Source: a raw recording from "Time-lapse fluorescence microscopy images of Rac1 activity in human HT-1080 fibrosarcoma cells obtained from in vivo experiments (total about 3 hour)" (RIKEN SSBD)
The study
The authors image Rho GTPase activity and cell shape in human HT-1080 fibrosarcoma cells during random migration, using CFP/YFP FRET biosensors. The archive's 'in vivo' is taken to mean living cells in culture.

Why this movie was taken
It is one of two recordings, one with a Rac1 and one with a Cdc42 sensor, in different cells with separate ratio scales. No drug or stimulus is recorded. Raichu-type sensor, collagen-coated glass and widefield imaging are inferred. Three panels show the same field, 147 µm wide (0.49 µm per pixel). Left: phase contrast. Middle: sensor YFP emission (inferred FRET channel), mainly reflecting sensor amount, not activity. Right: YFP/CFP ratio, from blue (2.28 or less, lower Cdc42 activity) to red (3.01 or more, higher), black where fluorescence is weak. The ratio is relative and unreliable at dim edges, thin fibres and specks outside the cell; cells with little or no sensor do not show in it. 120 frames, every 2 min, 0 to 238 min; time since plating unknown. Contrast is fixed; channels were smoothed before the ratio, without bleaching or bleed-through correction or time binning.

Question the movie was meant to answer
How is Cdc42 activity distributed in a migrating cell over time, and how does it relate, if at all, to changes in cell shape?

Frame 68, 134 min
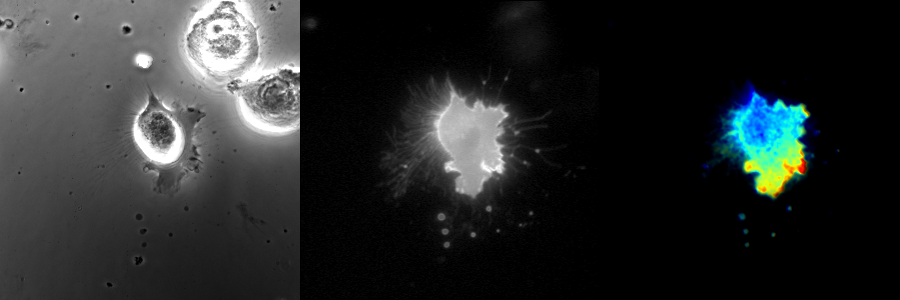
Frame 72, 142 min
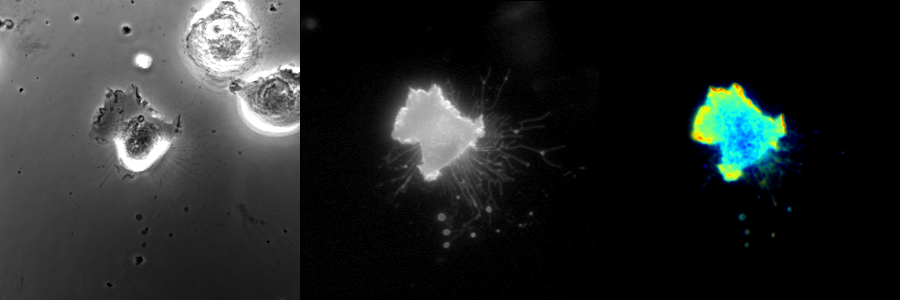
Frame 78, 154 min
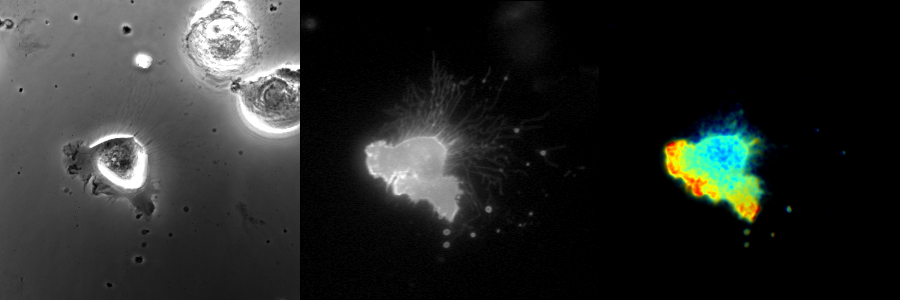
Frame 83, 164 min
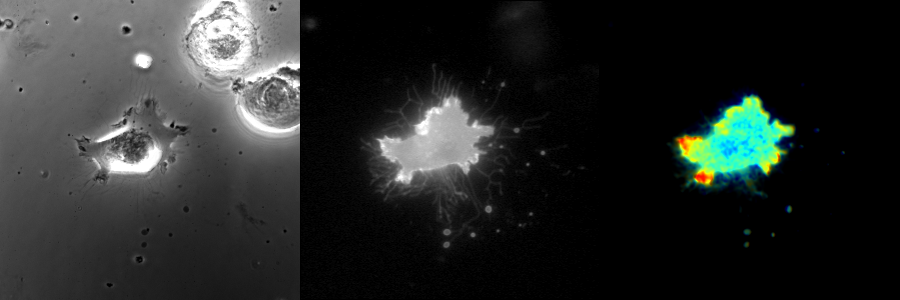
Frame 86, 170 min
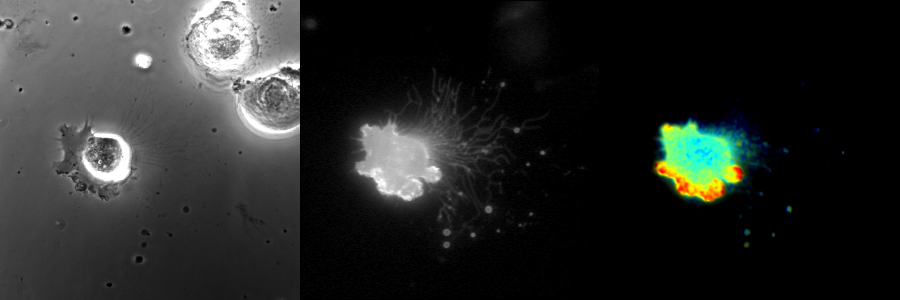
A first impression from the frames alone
Cdc42 ratio rises on recently recoiled edges before they visibly re-advance, the reverse of the usual order. Across the cell the ratio tracks the movement just past better than the movement to come. On three recently recoiled edges, however, the rim ratio is raised before a clear advance. At 192-196 min the edge is still drawing in while its ratio climbs from about 2.4 to 2.7. Cdc42 may follow protrusion at established fronts but help start it on edges just released from tension (guess). A thick rounded edge replacing a dim lamella could also raise the apparent ratio, and small advances within 2 min could be missed.

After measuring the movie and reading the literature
Recoiled cell edges regain Cdc42 signal, then re-advance
In one cancer cell, edges that had just snapped back and were about to push out again had usually already regained some Cdc42 signal, but pictures taken every two minutes cannot show whether the signal or the turn-around came first.

The test that would settle this claim, imaging fast enough to see the edge turn, cannot be run: frames are 2 min apart, there is one cell, and no control sensor or second movie.

What is seen. This cell repeatedly lets go on one side, recoils within one or two frames and spreads again. Over the whole edge, the Cdc42 ratio follows past movement better than coming movement (0.64 against 0.44). Of the three named events, one is clear. At 126 min the rear has recoiled 14 um and its rim has risen from 2.54 to 2.73, and the advance follows. The other two are mixed. At 140 min the raised arc on average keeps retracting. At 196 min one line rises by 0.12 while drawing in, the neighbouring line is flat, and the large jump to 2.80 comes with the advance already visible.

Across 130 recoiled arcs, a higher rim ratio goes with a less inward next step (rho 0.34, frame-bootstrap CI 0.16-0.50), also without the named frames and after allowing for brightness. Eight of 130 re-advance, with median +0.035 over the cell median against -0.033 for the 85 that keep retracting. But all eight are below the average advancing rim. Of 16 raised arcs, 5 re-advance and 6 keep retracting. With a looser mask only 1 of 10 raised arcs re-advances, and the loosest mask gives no significant group difference.

What is untested. A simulated edge whose sensor trails velocity by 15-30 s, seen every 2 min, gives a similar link and the same partial recovery before re-advance. The edge may turn inside the interval. This is my preferred reading, but two measurements go against its simple form. On recoiled edges the ratio relates more to the next step (0.32) than to the past one (0.12), and on advancing edges the reverse (0.03 against 0.25); one fixed delay does not give both. Passive recoil, for which Cdc42 would not matter, could cause this, as could a real lead. Thickening or ruffling also contributes: re-advancing rims are brighter, and bright interior patches carry a raised ratio. My check on arcs turning one frame later proved uninformative and is not counted.

Literature. For Rac1, a rise during retraction and before protrusion onset is published with optogenetic tests (PMC8942371). In HT-1080 with a Cdc42 sensor, the same group reports that shape change precedes activity and that the early rise predicts protrusion (PMC4669460). Kunida 2012 could not be read. What is left as new is the split between recoiled and advancing edges, in one cell, with the order unresolved.

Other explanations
(1) Cdc42 rises first on recoiled edges and helps start protrusion. For: 126 min; the link to next step exceeds that to past step on recoiled edges, reversed on advancing edges. Against: a 15-30 s delay gives much of it; 6 of 16 raised arcs keep retracting; at x85 the large rise comes with the advance. No causal test. About 20%.

(2) Thickness, folding or ruffling of the gathered edge raises the ratio. For: re-advancing rims are brighter (0.59 against 0.51); brightness itself predicts the next step (partial 0.24); bright interior patches, seen in 21 of 120 frames, have ratio +0.09. Against: partial r for ratio stays 0.36 given brightness; interior brightness and ratio are otherwise uncorrelated (median rho -0.06); the bright patch at 196 min is only +0.06. About 22% as the main cause.

(3) Motion between CFP and YFP exposures (200-400 ms each in this lab's setup). The raised rim is several px wide and mean motion is below 0.1 px in that time; a snap could be faster. Not testable without raw channels. About 3%.

(4) Selection of three events or display effects. The trend persists without the named frames. About 5%.

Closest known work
Nearest for this phenomenon: PMC8942371 (passages opened). Rac1-GTP rises during retraction, peaks at maximal retraction speed and is high 20-30 s before protrusion onset; light-driven Rac1 restrains retraction. Differs: Rac1, fast imaging, other cells; Cdc42 stated as not analysed.
Nearest for this system: PMC4669460 (passages opened). HT-1080, Raichu-Cdc42; shape change precedes activity; the initial rise predicts protrusion. Differs: edges pooled, not split by recent recoil.
PMC2573959 (passages opened): HT-1080 with Raichu probes, 1-min imaging; shape change precedes Rac1/Cdc42, peak at 6-8 min; pooled edges.
PMC4766498 (passages opened): Cdc42 stays active in stalling and retraction of drug-pulsed REF52 edges.
PMC10297213 (passages opened): model in which velocity follows the rate of GTPase activation.
PMC10881163 (abstract only): Cdc42 active at keratinocyte trailing edges.
Left as new: only the split in one cell, Cdc42 ratio tied more to the next step on recoiled edges and to the past step on advancing ones.

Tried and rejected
- Loosest mask (0.22), which included the retraction-fibre halo, gave a weaker, partly non-significant result; tighter masks used after seeing this, so mask choice matters.
- Clipping of the red end: my first checks (and a check at >2.99) were invalid because the decoding tops out at 2.94. Redone at >2.91: 10.8% of advancing and 0% of recoiled points touch the limit; removing them leaves 0.02 and 0.32. Very high values are still compressed.
- Later-turn test: no difference, then shown by simulation to have no power. Not counted.
- Display, smoothing and decoding: the ratio was read from a colour panel after smoothing of both channels (sigma 1.2 px), which mixes rim with neighbours; central halves of arcs were used. No time binning, so time order is not altered by processing, but 2-min sampling can itself create the apparent lead.
- Direction bias: rim dr is 0.02-0.08 by edge orientation, uncorrected; the retracted top edge may be offset by this, but one edge changing over time is not explained.
- The simulation is a simple symmetric random edge with tuned noise, not a fit to the cell.
- Positive control: the same measure finds high rims on advancing edges (+0.15) and low ones on retracting edges.
- A circular shift of the event list never reached the observed rho (largest 0.27).

